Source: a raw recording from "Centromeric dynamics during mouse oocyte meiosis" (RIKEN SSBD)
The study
Confocal time-lapses of mouse oocytes in meiosis, following SUMO, PIAS ligases, Sgo2 and PP2A at centromeres, and centromeric cohesion.

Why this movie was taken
It is one of many recordings of oocytes expressing tagged SUMO pathway proteins. Going by the folder name, this oocyte expresses SUMO3 in its non-conjugatable (ga) form, which cannot be attached to target proteins; the set also has conjugatable (gg) SUMO2 and UBC9, so this is probably a control. Green is the tagged SUMO; magenta is not named but is probably H2B-mCherry (chromosomes). Maximum projection of 10 planes 2.7 µm apart, so depth is lost. 0.085 µm per pixel, field 30 µm. 112 frames, about 6.62 min apart, 0 to 734.3 min; the stage at time 0 is not recorded. It is one of two recordings in the session, probably consecutive parts. Whole-field jumps are probably microscope re-centring. Images are smoothed, gamma 0.8, with one fixed contrast per channel, so a weak channel may show mostly background; bleaching is uncorrected. The recording was not selected for its content and may be uneventful.
Question the movie was meant to answer (inferred): where is non-conjugatable SUMO3 in the oocyte relative to the chromosomes, and does this change over the recording?

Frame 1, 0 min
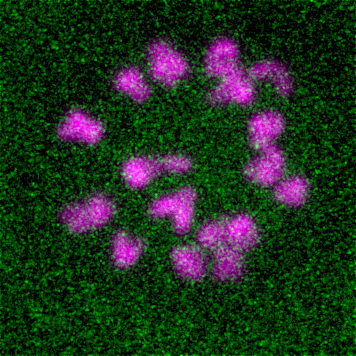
This mouse oocyte is in meiosis I, when 20 bivalents, each a pair of homologues joined by crossovers and arm cohesion, must biorient on a spindle built without centrosomes. Separase then cleaves arm cohesin to part the homologues, while Sgo2-PP2A protects centromeric cohesin so that sister chromatids stay together until meiosis II. From other work, SUMO, attached through UBC9 and PIAS ligases, regulates centromere and chromosome proteins in dividing cells. SUMO3ga lacks the C-terminal diglycine needed for attachment, so it should report where free SUMO goes; chromosomal enrichment of the conjugatable form but not of this one would point to conjugation.

The oocyte is in early prometaphase I. The preceding recording of what looks like the same oocyte ends in nearly this chromosome arrangement, about 85-95 min after SUMO3ga was lost from a bright nucleus 25 µm wide. The chromosomes, presumably marked by H2B-mCherry, are condensed into separate compact or bent bodies, as expected of bivalents, and lie mostly around a chromosome-poor centre. No aligned plate has formed. In other mouse oocytes, a young spindle pushes bivalents outward into such a ring, but no spindle is labelled here, and projection merges some bivalents.

SUMO3ga is faint and not even: a round zone about 18 µm wide, including the chromosome-poor centre, is roughly 1.6 times brighter than the rim around it. Organelles packed around the young spindle could exclude SUMO3ga from that rim; in other work, ER-like vesicles and then mitochondria surround the meiosis I spindle (PMC6959240). No centromeric foci stand out from noise.

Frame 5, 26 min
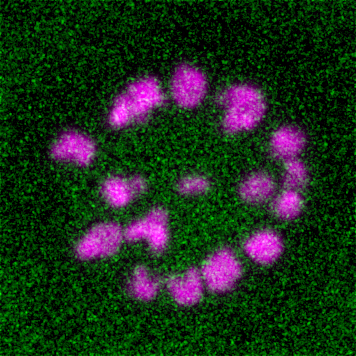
The bivalents are spacing out around the chromosome-poor centre without yet congressing, which supports early prometaphase I. The group stays about 21 µm across, but a cluster of four on one side opens into an evenly spaced arc, making the ring more regular. Most bivalents keep their neighbours and shift only a few micrometres relative to each other in 26 min. This suggests gradual pushing by growing, still unsorted microtubules, probably with motors on the chromosome arms; other work shows that mouse oocytes form stable end-on kinetochore attachments only hours later. A small body parts from its neighbour by 7 min and remains near the ring's centre; with depth lost, it could lie above or below the others, so the ring may be a projected shell.

The round SUMO3ga zone persists inside the ring, still about 1.6 times brighter than the rim just outside. SUMO3ga over the bivalents is only about a tenth above the gaps between them, and its specks do not persist from frame to frame, so there is no evidence that free SUMO accumulates at centromeres.

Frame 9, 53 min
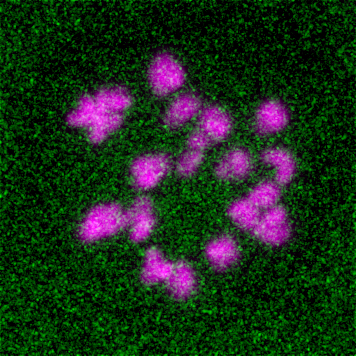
The bivalents are leaving the ring and starting to rearrange individually, though none has formed a plate. A mass on one side of the ring resolves into about three bodies by 46 min, and these move a few micrometres inward until the smallest nearly touches the lone central body. Elsewhere, two rim bivalents converge into a cluster and three others gather on the opposite side. The whole group stays about 20 µm across, but its empty centre shrinks to roughly 7 µm and lies off to one side.

Because neighbours move in different directions, rotation of a rigid shell is unlikely to explain all of this, though tilting or overlap in depth could contribute. Bivalents are probably being carried along a spindle surface that is becoming organised, by motors on arms and lateral kinetochore contacts. Without a spindle label this is a guess.

SUMO3ga still fills the zone occupied by the bivalents and stays lower in the rim around it. A speck beside one bivalent at 33 min is gone by 40 min, so it marks no stable centromeric pool.

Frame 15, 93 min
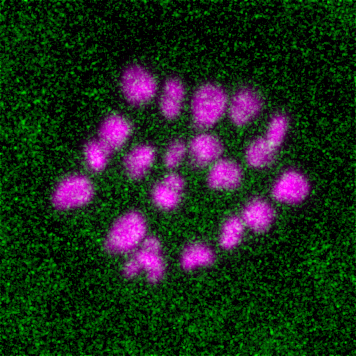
The bivalents spread apart while the whole set turns as a group, still with no metaphase plate. Clusters merged at 53 min open mostly after 66 min, and by 93 min about 20 separate bodies can be counted, as expected for a full set of unseparated homologue pairs. One cluster resolves into four, three strung along the rim and one lying further inside. The group stays roughly 20 µm across, so the spreading is redistribution rather than expansion.

Rim bivalents on all sides shift in the same rotational sense by about 20-35°, largely keeping their order. Unlike the previous interval, much of this motion is therefore shared; a turning spindle or a rolling oocyte could produce it. The opening clusters need local movement or tilting too. About five bodies inside the rim fit a projected shell better than a simple belt seen end-on. The bivalents share no common long axis, so nothing yet suggests coordinated biorientation.

SUMO3ga keeps its brighter zone among the bivalents and its dimmer rim, without persistent chromosomal foci.

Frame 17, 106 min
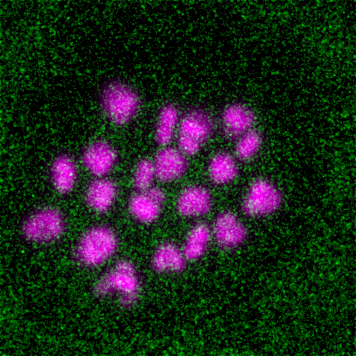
The bivalents keep reshuffling locally and have still not congressed, while the shared rotation of the previous interval stops. The whole set shifts about 2.7 µm, mostly after 99 min. Re-centring, oocyte drift or spindle movement could cause this, and it says nothing about attachment. Once that shift is discounted, most bivalents move under 2 µm relative to the group, in differing directions. Two on the rim move toward the inner ones, largely by 99 min, shrinking what remains of the chromosome-poor centre. Elsewhere two touching pairs come apart, and one partner draws closer to a different neighbour. This fits weak, changeable microtubule contacts, with bivalents pushed and pulled individually, although tilting could mimic some of it.

About 20 bodies can still be counted, so no homologues have visibly separated. Their long axes remain unaligned, giving no sign of common biorientation.

SUMO3ga stays brighter within the chromosome group than in the rim around it. Specks over the bivalents change from frame to frame, so free SUMO still shows no stable chromosomal foci.

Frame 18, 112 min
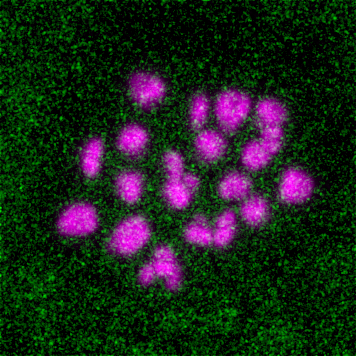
The bivalents are still jostling individually, without congressing, as the whole set moves about 3 µm together in one frame interval. That shared step could be re-centring, oocyte drift or spindle movement. Once it is discounted, most bivalents shift by 1 µm or less, in differing directions, so the shuffling continues at a modest pace.

New contacts form while others break. One rim bivalent moves toward an inner neighbour, linking three bodies into a chain. Two more pairs close up on the adjacent flank, where one outer bivalent moves inward, and two inner bivalents that had been touching come apart. Transient contacts like these fit lateral, frequently changing microtubule attachments, probably with motors on the arms, but overlap in depth could also make bodies appear to join. About 20 remain countable, and their axes still point in different directions, so there is no sign of homologue separation or common biorientation.

SUMO3ga keeps its brighter zone among the bivalents, with no chromosomal focus above noise.

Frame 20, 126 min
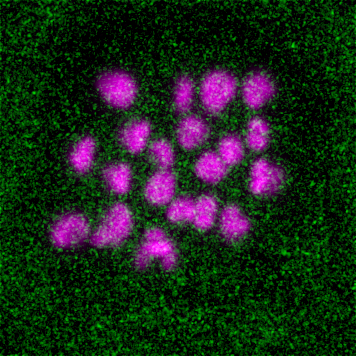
The bivalents keep exchanging neighbours, but they neither draw together nor form a plate. The set drifts about 1.5 µm; once that is discounted, individual bivalents move up to about 2 µm in differing directions. The three-body chain on the rim breaks, first at its outer link by 119 min and then at its inner one, as its innermost member closes on an inner bivalent. That inner bivalent separates from its former partner, their centres going from about 2.7 to 5 µm apart. Elsewhere, one bivalent approaches the central group.

Contacts lasting only 7-20 min support weak, reversible attachment to unsorted microtubules rather than adhesion between bivalents. The group's outline stays at about 20-22 by 16-17 µm, with no narrowing, so these movements are still exchange of position rather than congression. About 20 bodies remain, with no visible homologue separation.

SUMO3ga remains a little brighter within the chromosome group than around it, and its specks over bivalents do not persist.

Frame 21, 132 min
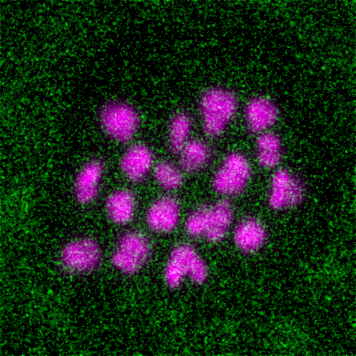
The bivalents turn together slightly while contacts between neighbours keep changing, so prometaphase I continues without a plate. The whole set shifts about 2 µm, a step that could be re-centring or drift. Once that is discounted, rim bivalents on all sides still move in the same rotational sense, by roughly 5-10°, while the group stays about 20 µm long. A turning spindle or a rolling oocyte could carry them, so the shared rotation that had stopped by 106 min has partly resumed.

Local motion adds to this: one bivalent closes on an inner neighbour, from about 3.3 to 2.4 µm between centres, and another touching pair now overlaps as one two-lobed body. Two other contacts open. This again fits short-lived microtubule attachments, although tilting could create the overlap. The group is only about 1 µm smaller in each direction, too little to claim congression, and no homologues visibly separate.

SUMO3ga keeps its brighter zone among the bivalents; a bright speck over one bivalent at 126 min is gone.

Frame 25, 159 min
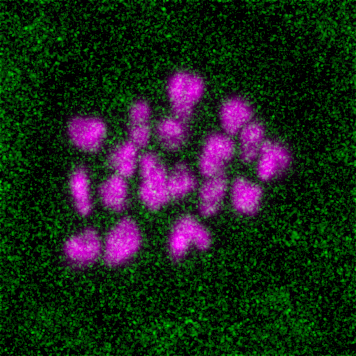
The bivalents turn together again and draw closer along one axis, but they still form no plate. The set wanders several micrometres between frames, probably through re-centring or drift. Once that is discounted, most rim bivalents share a rotation of about 10°, so the turning seen by 132 min continues. Two on one flank instead move inward, and the group's shorter width falls from about 16 to 14 µm while its length stays near 20 µm. Early congression or tilting could explain this.

Inside, contacts are remade: an overlapping pair separates from about 1.8 to 3 µm between centres, and one partner joins two inner bivalents that have just closed on each other. One slim bivalent lengthens by about 1 µm and stays two-lobed from 146 min. This could be homologues pulled apart while still linked, or the bivalent tilting into view. Other long axes still differ, so common biorientation is not established.

SUMO3ga shows no lasting chromosomal focus. It is dimmest in the rim just outside the chromosome group, about 30% below the outer cytoplasm, but brighter again among the bivalents, so it is not simply excluded from their surroundings.

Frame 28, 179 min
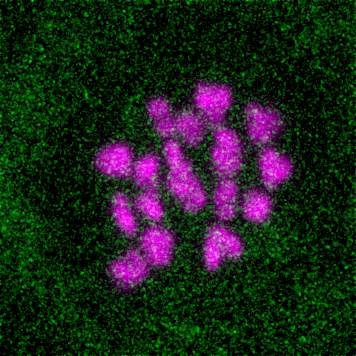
The bivalents close in from two opposite flanks while many of their long axes come closer to parallel, the first hint that forces on them are becoming ordered along a common direction. After discounting drift, the group narrows along that flank-to-flank direction from about 18 to 15 µm and lengthens by less than 1 µm at right angles. Its outline is now longest obliquely, about 19 µm, and at least six elongated bivalents lie at a steep angle to that long axis, about 60° on average. A spindle changing from ball to bipolar could do this, but tilting could too, and no plate has formed. Shared rotation is down to a few degrees.

Contacts remain brief: two inner bivalents close to about 2 µm by 165 min, then part to 3 µm. Two others, side by side at 159 min, overlap by 172 min and form one elongated mass, and two rim bodies merge in projection, so fewer than 20 are countable.

SUMO3ga still forms a slightly brighter zone among the bivalents inside a dimmer rim, without lasting chromosomal foci.

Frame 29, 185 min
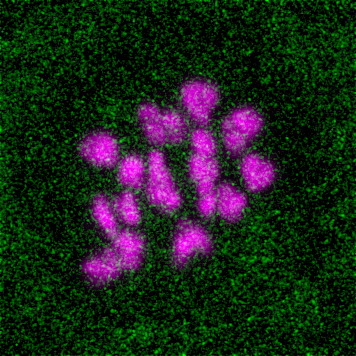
The bivalents keep their partial alignment but stop drawing in, so the hint of an ordering spindle neither strengthens nor reverses. Once a shared shift of nearly 2 µm is discounted, the group's dimensions are almost unchanged, and bivalents on opposite sides share a turn of about 4°. This turn is opposite in sense to the one in the step before, so the set is rocking rather than turning steadily.

Inside, the bivalents on one side of the centre close end to end into a single file about 7.5 µm long, roughly parallel to the other elongated bivalents and oblique to the group's long axis. A neighbouring bivalent moves against its end, from about 2.7 to 2 µm between centres. The elongated mass beside it shortens by about 1 µm, and two outer bivalents close from about 2.8 to 1.7 µm. Microtubules may be sliding bivalents along a common direction, but tilting could also stack them in projection. No homologues visibly separate.

SUMO3ga is unchanged: slightly brighter among the bivalents than in the rim around them.

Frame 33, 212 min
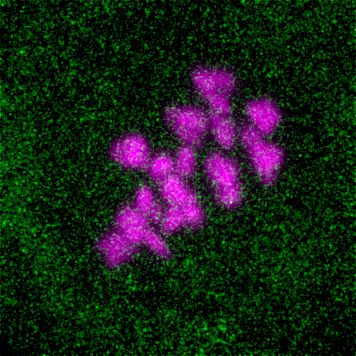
The bivalents are gathering into a loose band and lie mostly across it, the strongest sign so far that a bipolar spindle is ordering them. Bivalents on both flanks move inward, narrowing the group from about 13 to 11 µm, mostly by 198 min, while its length stays near 19 µm. One slim flank bivalent merges with its inner neighbour in projection, and another on the opposite flank docks against the inner chain. At least five elongated bodies now run steeply across the band, at about 65-70° to it on average, as expected if opposing kinetochore pulls stretch bivalents along the spindle axis.

This is probably early congression, though tilting could also narrow the group, and at least one bivalent remains outlying. The single file seen at 185 min breaks by 205 min, so end-to-end contacts remain transient. No homologues visibly separate.

SUMO3ga evens out: the zone among the bivalents is now only about 1.3 times brighter than the rim around it, and no lasting chromosomal foci appear.

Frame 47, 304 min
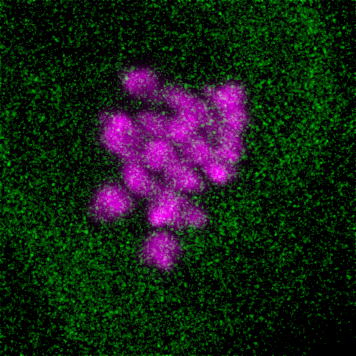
The bivalents briefly organise into a much clearer array than before, then lose that appearance, so congression is advancing but no stable metaphase plate has formed. From 225 min the inner gaps close, and by 245-258 min the bivalents form a bent band, only about 5-6 µm across in its narrower arm. At 271 min many stretched bivalents lie parallel and across the band, which strongly supports bipolar pulling on homologous kinetochores. By 304 min the bivalents instead form a broad patch about 12 µm across, with shorter, less parallel bodies and several outliers. Tilting of the spindle toward a more end-on view would round the bodies and widen the band; lost attachments during error correction could also scatter them. Projection cannot separate these. No homologues visibly separate.

SUMO3ga loses its brighter zone among the bivalents by about 245-265 min. It is then low over the bivalents and lowest on one flank, and brighter in the cytoplasm on the other, again without chromosomal foci. One-sided dimming is weak evidence for exclusion from a spindle. A signal-poor corner, present from about 245 min, may be the oocyte edge, but drift prevents reading this as spindle migration.

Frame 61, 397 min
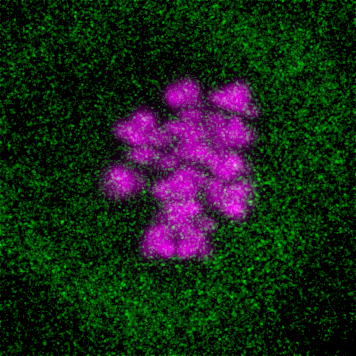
The bivalents come under ordered bipolar pulling again, but still do not settle into a tight metaphase plate. The broad patch gathers into an oblique band by 337-351 min. At 364-384 min several stretched bivalents lie parallel and across it; one slim body is about 5 µm long, as expected when opposing kinetochore pulls stretch homologues still joined by chiasmata. Several bivalents remain offset toward either flank. By 397 min the group has turned and rounded bodies predominate, so the parallel array is again hard to see. Its return after the disorder at 304 min makes a turning or tilting spindle more plausible, though reattachment during error correction could contribute. No homologue sets have parted, so anaphase I has not visibly begun.

SUMO3ga is low over the bivalents and lowest on one flank of the band, about half its level beyond the band's ends, but it is bright close to the opposite flank. A spindle that excluded it should dim both sides, so a slope in depth or organelles to one side could equally explain the pattern. The signal-poor corner still cannot be told apart from the oocyte edge.

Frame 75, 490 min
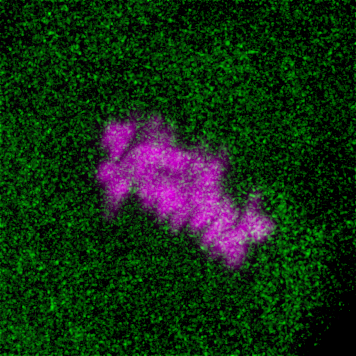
The bivalents now settle into a metaphase I plate that lasts, which suggests that most homologue pairs have bioriented. At 410 min the group is a column with two bodies still off one flank. By 430 min it has turned about 40°, and slim bivalents lie parallel across it, with one body apart at its end. After another 20-25° of turning, by 443 min that body has joined a band about 7-8 µm wide and 16-17 µm long, which largely keeps its shape and direction through 490 min. The fast turn probably reoriented the spindle or oocyte, which supports tilting in the earlier disorder; the stability afterwards fits attachments that now hold under tension.

At 490 min the plate's centre shows two strands with a dim gap. This could be homologues starting to part, but they have not moved apart as two sets, so anaphase I is not established.

SUMO3ga is nearly level: its signal over the plate is about the same as on the two flanks where the spindle should lie, so neither enrichment nor clear exclusion is seen. The empty corner with a curved border is now best read as the oocyte edge, about 8 µm from the plate's end.

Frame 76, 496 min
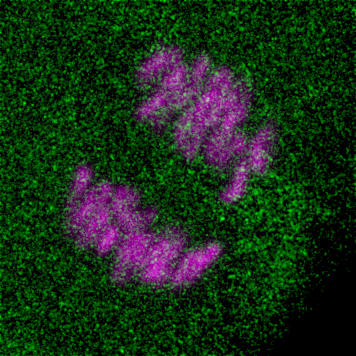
The oocyte has entered anaphase I. Within one frame interval, the metaphase plate splits into two chromosome sets whose centres lie about 12 µm apart, across the former plate. Separase has presumably cleaved arm cohesin, freeing homologues for the spindle to pull and push apart at roughly 2 µm/min on average. The dim gap at 490 min was therefore probably homologues beginning to part.

The near-synchronous split fits a shared APC/C trigger acting on mostly bioriented bivalents. Many chromosomes stretch along the separation axis, as expected if centromeres lead and arms trail. One at the edge of a set extends back toward the midzone and may be lagging, but no continuous bridge joins the sets. Whether sister centromeres stay together cannot be resolved.

SUMO3ga remains diffuse, with no lasting focus on chromosomes and no clear enrichment between the sets. The separation axis runs roughly parallel to the nearby oocyte edge, and no polar body is visible.

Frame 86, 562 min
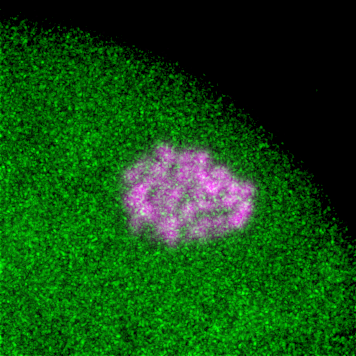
The oocyte finishes pulling the homologue sets apart, and the one set then in view compacts without a visible return to interphase. By 509 min the sets are at least 18 µm apart, up from 12, so the spindle has probably elongated. One chromosome at the edge trails about 8 µm toward the other set. At 516 min much of the visible set lies outside the field, so whether the set seen afterwards is the same one is uncertain.

By 529 min that set is a mass about 9 µm across with no trailing arm. It becomes a rounder disc at 542-549 min, then an uneven 11 × 8.5 µm mass. Probably a new meiosis II spindle is rearranging it, viewed partly end-on; brief partial decondensation is less likely. The set lies 3-4 µm beneath an edge whose gentle curve suits an oocyte, not a polar body. The partner set, furrow and polar body are not seen.

SUMO3ga roughly doubles in the cytoplasm between 496 and 536 min and stays nearly level with its surroundings over the chromosomes. At the same stage in a SUMO2gg oocyte from this session, signal over the chromosomes reaches about twice its surroundings. That contrast is what conjugation-dependent recruitment to anaphase and telophase chromosomes would produce, though one oocyte with a different SUMO is limited evidence.

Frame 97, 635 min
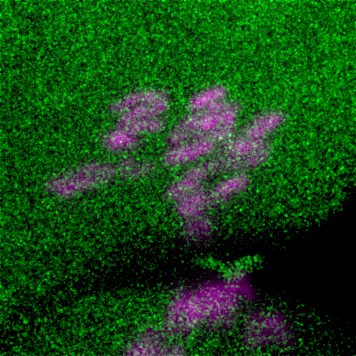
The oocyte enters meiosis II, and the chromosomes it kept leave their compact mass and scatter, probably as a new spindle works on them. The mass narrows into a band about 14 µm long by 595 min, which may be a face-on set turning edge-on as the oocyte rolls. It then opens into a loose chain by 609 min and dispersed bodies by 622 min. They spread widest at 615-628 min, over at least 26 µm, with one reaching the field's edge. By 635 min they are regathering, over about 20 × 13 µm, and many elongated ones lie roughly parallel, suggesting a shared spindle axis but no plate. Transient prometaphase II disorder fits, and another SUMO3ga oocyte and a SUMO2gg oocyte scatter similarly, but projection hides whether bodies are paired.

A separate compartment with its own chromosomes now lies across a dark gap, almost certainly the first polar body, so cytokinesis succeeded. The oocyte edge has changed sides, supporting rolling.

SUMO3ga fills both compartments and shows no foci on chromosomes. From 628 min it also marks a V-shaped structure in the gap, its point toward the polar body. This is probably the midbody remnant; in other work the mouse oocyte midbody has a cap directed at the polar body (PMC10654508). Because this SUMO cannot be conjugated, non-covalent binding or trapping would have to put it there.

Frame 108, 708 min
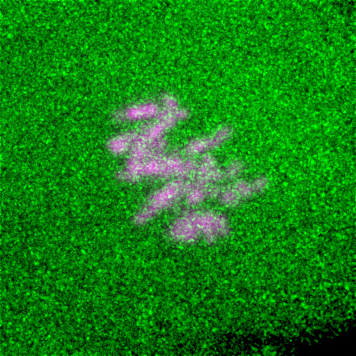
The oocyte is congressing its retained chromosomes on what is probably a bipolar meiosis II spindle. The scattered bodies gather by 648-662 min into an oblique band about 14-15 µm long and 7-9 µm wide. From 668 min the band loosens to roughly 9-10 µm wide, but it roughly keeps its direction and many slim chromosomes lie parallel across it. Opposing pulls on sister kinetochores would order them this way. This favours sisters still joined by centromeric cohesin, against premature loss during the scatter, although single chromatids cannot be excluded. Several bodies remain offset, including one cluster at the band's end, so this is late prometaphase II or a loose metaphase II. No sets separate.

The polar body leaves view after 655 min, and the visible edge ends up about 8-10 µm from the chromosomes. Rolling could explain both.

The V-shaped SUMO3ga structure between oocyte and polar body is now clear, about 5 µm wide and brighter than the cytoplasm at 648-655 min, before it too passes out of the field. This again suits a midbody remnant. SUMO3ga also brightens through the cytoplasm. It is level with its surroundings over and beside the chromosomes, so no exclusion is evident, and there are no lasting foci.

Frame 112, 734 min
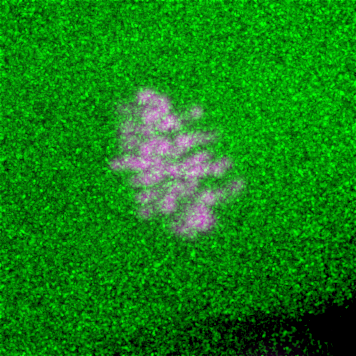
The oocyte is drawing its meiosis II chromosomes slightly closer together, but it ends the recording in late prometaphase II or a loose metaphase II, without a tight plate. The array is widest at 708-714 min, when slim chromosomes stand clear on one flank. It closes up by 721 min, as those chromosomes move inward and the offset end cluster stacks against the rest. By 734 min it is about 1-1.5 µm narrower across than at 708 min, at similar length. Chromosomes on both sides still lie roughly parallel, consistent with sustained bipolar pulling, though tilting could also narrow the group. No sets separate; in other work, mouse oocytes wait at metaphase II for fertilisation.

Weak chromosome and SUMO3ga signal appears beyond the oocyte edge at 734 min, perhaps the polar body returning to view.

SUMO3ga is level over the chromosomes and the cytoplasm beside them, and single-frame specks do not persist. Across the recording, free SUMO shows no stable chromosomal or centromeric foci. Its clearest patterns were the brighter zone among the bivalents in early prometaphase I and the V-shaped structure beside the polar body.

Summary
Meiosis I parts homologues and meiosis II parts sisters. Kinetochores must therefore first biorient bivalents, and separase must then cut arm cohesin while centromeric cohesin is protected. This oocyte begins in early prometaphase I, with condensed bivalents around a chromosome-poor centre (0 min), about 85-95 min after its nucleus broke down, judging by a preceding recording that ends in nearly the same chromosome arrangement. About 20 bodies are countable by 93 min. They exchange neighbours through brief contacts (106-185 min), as expected of weak, unsorted microtubule attachments. They then gather into a band with elongated bivalents across it (192-271 min). That order is lost and regained, probably partly because the spindle tilts, before a plate holds from about 443 to 490 min. Anaphase I splits it by 496 min, and a probable first polar body is in view from 628 to 655 min. The retained chromosomes compact, scatter over at least 26 µm (615-628 min), then re-form a band with parallel chromosomes by 648-734 min. The recording ends in late prometaphase or loose metaphase II, without sister separation. The spindle, cohesin and separase are inferred, not labelled.

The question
The movie answers partly. Non-conjugatable SUMO3 forms no lasting chromosomal or centromeric foci at any stage. It is not uniform, however. In early prometaphase I it fills a round zone about 18 µm wide among the bivalents, about 1.6 times brighter than the rim around it; this fades by about 245 min. At 291-384 min it is dimmer over the chromosomes and on one flank, and from the metaphase I plate onward it is nearly level over and beside the chromosomes. The preceding recording shows a strong nuclear pool that is lost at nuclear breakdown. In one SUMO2gg oocyte of the same session, signal over the chromosomes reaches about twice its surroundings in anaphase and telophase I, which this SUMO3ga oocyte does not show, as expected if recruitment needs conjugation. Weak centromeric enrichment could be missed, because early signal is near noise, depth is projected and no centromere is marked. One oocyte with a different SUMO is not a full control; several SUMO3gg oocytes at matched expression are needed.

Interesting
1. The early zone of SUMO3ga includes the gaps between bivalents, so it is not bound mainly to chromosomes. Organelles around the young spindle may exclude SUMO from the rim; in other work, ER-like vesicles and mitochondria surround the meiosis I spindle (PMC6959240). Two other SUMO3ga oocytes show the dim rim, but their centres are no brighter than outer cytoplasm. Confidence in the pattern is good, in the cause low. An inert fluorescent protein with a mitochondrial dye in single planes would test this.

2. SUMO3ga marks a V-shaped structure about 5 µm wide between oocyte and polar body (628-655 min). It is probably the midbody remnant, which has a cap toward the polar body in mouse oocytes (PMC10654508). Non-conjugatable SUMO there would mean binding or trapping without conjugation. Confidence is moderate. Co-imaging MKLP1 and an inert protein would test it.

3. SUMO3ga brightens several-fold late. Two other SUMO3ga oocytes and a SUMO2gg oocyte do the same, so a chance change of imaging depth in this oocyte is not the main cause. Continued translation of the introduced construct is likely, but unproven; a translation block would test it.

4. Retained chromosomes scatter at 615-628 min, then regain a band within about 20-35 min. Another SUMO3ga oocyte and a SUMO2gg oocyte scatter similarly, which favours a step in meiosis II spindle reassembly over a defect peculiar to this oocyte. Labelled centromeres and tubulin in three dimensions, compared with uninjected oocytes, would test sister pairing and any construct effect.

